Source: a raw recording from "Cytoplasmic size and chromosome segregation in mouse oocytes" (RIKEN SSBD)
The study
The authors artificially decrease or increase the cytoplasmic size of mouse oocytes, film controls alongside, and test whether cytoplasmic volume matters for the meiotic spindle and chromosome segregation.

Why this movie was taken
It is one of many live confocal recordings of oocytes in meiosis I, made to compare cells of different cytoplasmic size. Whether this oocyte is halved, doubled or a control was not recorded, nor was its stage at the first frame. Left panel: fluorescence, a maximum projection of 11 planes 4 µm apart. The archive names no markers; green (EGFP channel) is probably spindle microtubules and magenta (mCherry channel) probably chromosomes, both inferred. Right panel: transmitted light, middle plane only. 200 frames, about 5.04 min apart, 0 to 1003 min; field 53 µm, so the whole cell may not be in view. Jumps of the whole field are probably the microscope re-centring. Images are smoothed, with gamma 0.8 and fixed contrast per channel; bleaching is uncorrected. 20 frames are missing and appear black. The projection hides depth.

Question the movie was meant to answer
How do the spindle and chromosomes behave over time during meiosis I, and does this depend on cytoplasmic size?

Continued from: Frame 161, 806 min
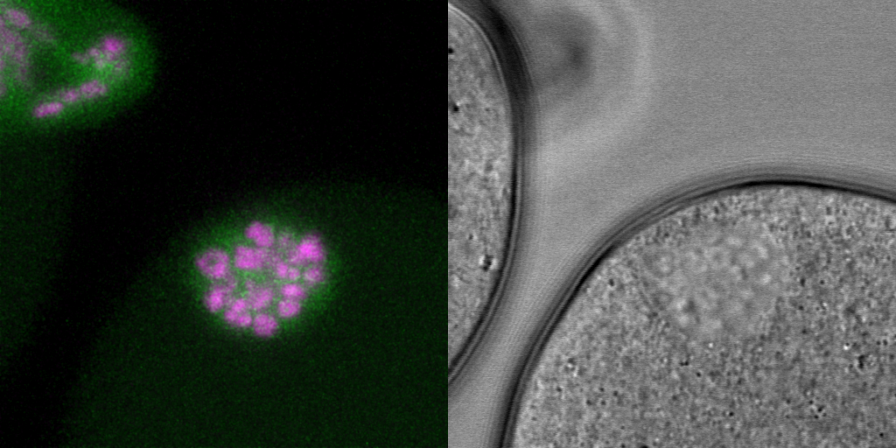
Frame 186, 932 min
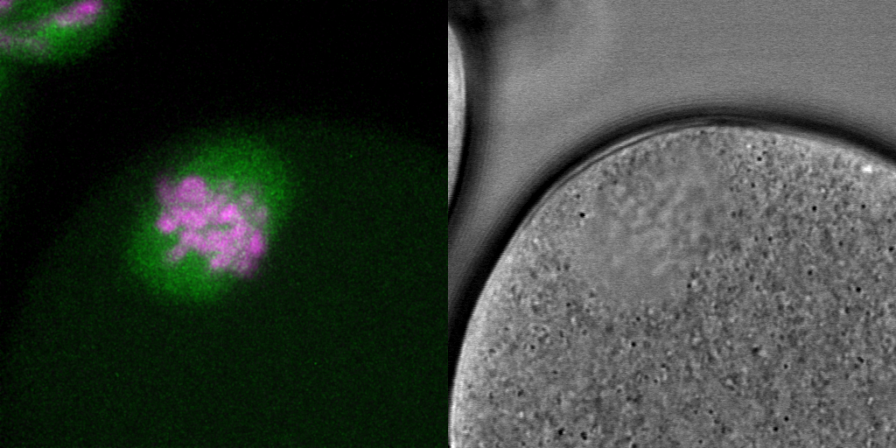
The followed oocyte is still in meiosis I, and its spindle has now turned from nearly end-on to mostly in profile, showing one undivided group of chromosomes between two poles. The bivalents kept the familiar plate pattern through 847 min, and the spindle looked roundest, about 16 by 15 µm, at 847–872 min. From 867 min several bivalents looked more rod-like as presumed microtubules emerged at the plate's margin, and most of the turn came between 912 and 932 min.

Two chromosome-free caps now flank a single band about 14–15 µm wide and roughly 11 µm thick, on a spindle about 20 µm long. This confirms the tilted-plate reading and argues strongly against an anaphase hidden in depth, at least 12.5 hours after nuclear breakdown. The spindle is still a little shorter than in its earlier profile view, so residual tilt probably adds to the band's thickness; imperfect alignment may too. Checkpoint restraint of APC/C remains a plausible guess.

The spindle lies oblique to the nearby cortex, with one pole close beneath its curve in projection, but no bulge forms there. Spindle and whole-cell rotation cannot be distinguished. The neighbour's probable polar body keeps condensed chromosomes.

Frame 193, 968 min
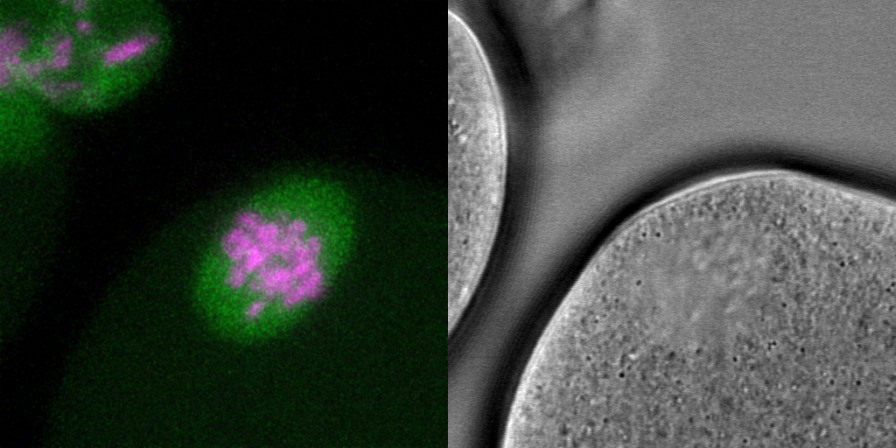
The followed oocyte keeps its bivalents together on a bipolar spindle and still shows no anaphase, at least 13 hours after nuclear breakdown. From 937 to 963 min its band opened into more separate, rounded bodies with gaps between them, then looked more compact again at 968 min. The spindle probably rocked slightly: both chromosome-free caps remained, while its projected length stayed near 20 µm to 963 min and reached about 22 µm at 968 min, as expected if it settled more fully into profile.

One bivalent lies off the band toward the deeper pole from 937 min onward. It neither rejoins the band nor advances steadily, so its kinetochores may be unevenly pulled, although tilt could exaggerate the offset. Incomplete alignment is compatible with continued checkpoint restraint of APC/C, but does not prove it. The other pole stays close to the curving cortex in projection; no bulge forms there.

The neighbour's probable polar body retains condensed, scattered rods and no visible spindle.

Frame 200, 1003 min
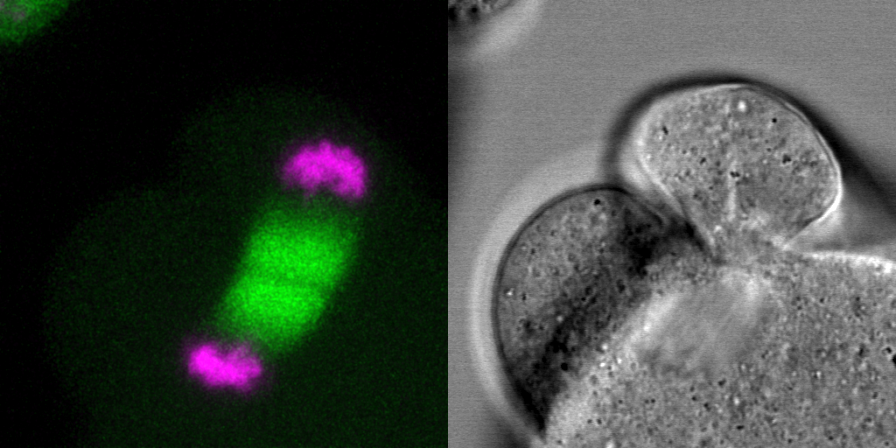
The followed oocyte finally undergoes anaphase I, at least 13 hours after nuclear breakdown, so its delay was not a permanent arrest. By 973 min its chromosomes stretch into rods along the spindle as the cortex bulges over the nearer pole, and by 978 min they spread poleward. APC/C has presumably freed separase to cleave arm cohesin; in other mouse oocytes the same Cdk1 loss that starts anaphase also drives the spindle into the cortex, making it protrude (PMC6168559).

Two sets sit about 17 µm apart by 988 min and 26 µm apart by 1003 min, while presumed microtubules concentrate between them. Antiparallel sliding probably drives this elongation. A thin dark midline, perhaps crowded overlap proteins excluding the marker, now crosses the midzone. Fine chromosome strands trail at 993–998 min and are gone by 1003 min, so no laggard is visible, though correct chromosome number is unproven.

The outer set lies in the probable forming polar body, whose neck has not closed. From 993 min a second bulge swells on the flank beside the inner set; both sets probably signal to nearby cortex through Ran-GTP. Two protrusions are also known from meiosis II, where one becomes the polar body (PMC6168559). Its fate is unseen.

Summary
In meiosis I, a mouse oocyte dismantles its nucleus, builds a spindle without centrosomes, aligns paired homologues and separates them into egg and polar body. The first oocyte kept its nucleus until 71 min and had lost it by 76 min; presumed microtubules rose from about 86 min and filled its chromosome region by 106 min. Between 181 and 217 min the field moved to a neighbour already past nuclear breakdown and forming a spindle. That oocyte gathered its bivalents repeatedly but loosely (252–469 min), then kept about 20 bodies in a plate seen nearly end-on until the spindle turned mostly into profile by 932 min. Anaphase began at about 973–978 min, and the sets were 26 µm apart at 1003 min, with the probable polar body still unclosed. The original oocyte began extruding its polar body at about 494–504 min, some seven hours after nuclear breakdown, and was closing it off by about 580 min. Checkpoint restraint of APC/C could explain the followed oocyte's delay, but it was not measured.

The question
This movie answers the question partly. It shows spindle and chromosome behaviour well: nuclear breakdown (71–76 min), a bipolar spindle with unstable alignment (252–469 min), a long-held plate (474–932 min) and anaphase (973–1003 min). The spindle was about 22–24 µm long when fully in profile, and no laggard was visible at 1003 min, though equal chromosome numbers were not shown. It does not answer whether cytoplasmic size matters. The size group is unrecorded, the whole cell is never in view, and the stage sequence joins two oocytes. Timing also varies among other recordings of this set, also of unrecorded size: anaphase came about 7.3 and 8.7 hours after nuclear breakdown in two, and had not come by 10.8 hours in a third. Such differences cannot be attributed to volume without measured sizes, more cells and matched controls.

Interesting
1. The followed oocyte entered anaphase at least 13 hours after nuclear breakdown, against 7–9 hours in other mouse oocytes (PMC6168559), while one bivalent lay off its band at 937–968 min. In halved mouse oocytes a single bivalent can keep the checkpoint active (PMC3220673), so unstable attachment may have prolonged it. The delay is fairly certain, its cause a guess, and tilt could exaggerate the offset. Filming Mad2 and securin, with and without Mps1 inhibition, would test this.

2. A second bulge swelled beside the inner chromosome set from 993 min. Both sets may have lain close enough to cortex to trigger Ran-GTP-dependent actin responses. Paired bulges also appeared at anaphase in two other recordings of this set, and in one the oocyte went on to keep one chromosome set and build a new spindle, so they need not mean a failed division. The bulge is clear; its cause and fate are not. Longer imaging with actin and myosin markers, plus Ran perturbation, would help.

3. The original oocyte's probable polar body kept condensed chromosomes around a microtubule-poor hollow for hours with no visible spindle. Another recording shows scattered, condensed polar body chromosomes for over four hours while its oocyte built a new spindle. The polar body may keep Cdk1 active yet lack factors for spindle assembly. The arrangement is fairly certain, the explanation speculative. A Cdk1 activity sensor, pole-protein staining and injection of oocyte cytoplasm could test it.

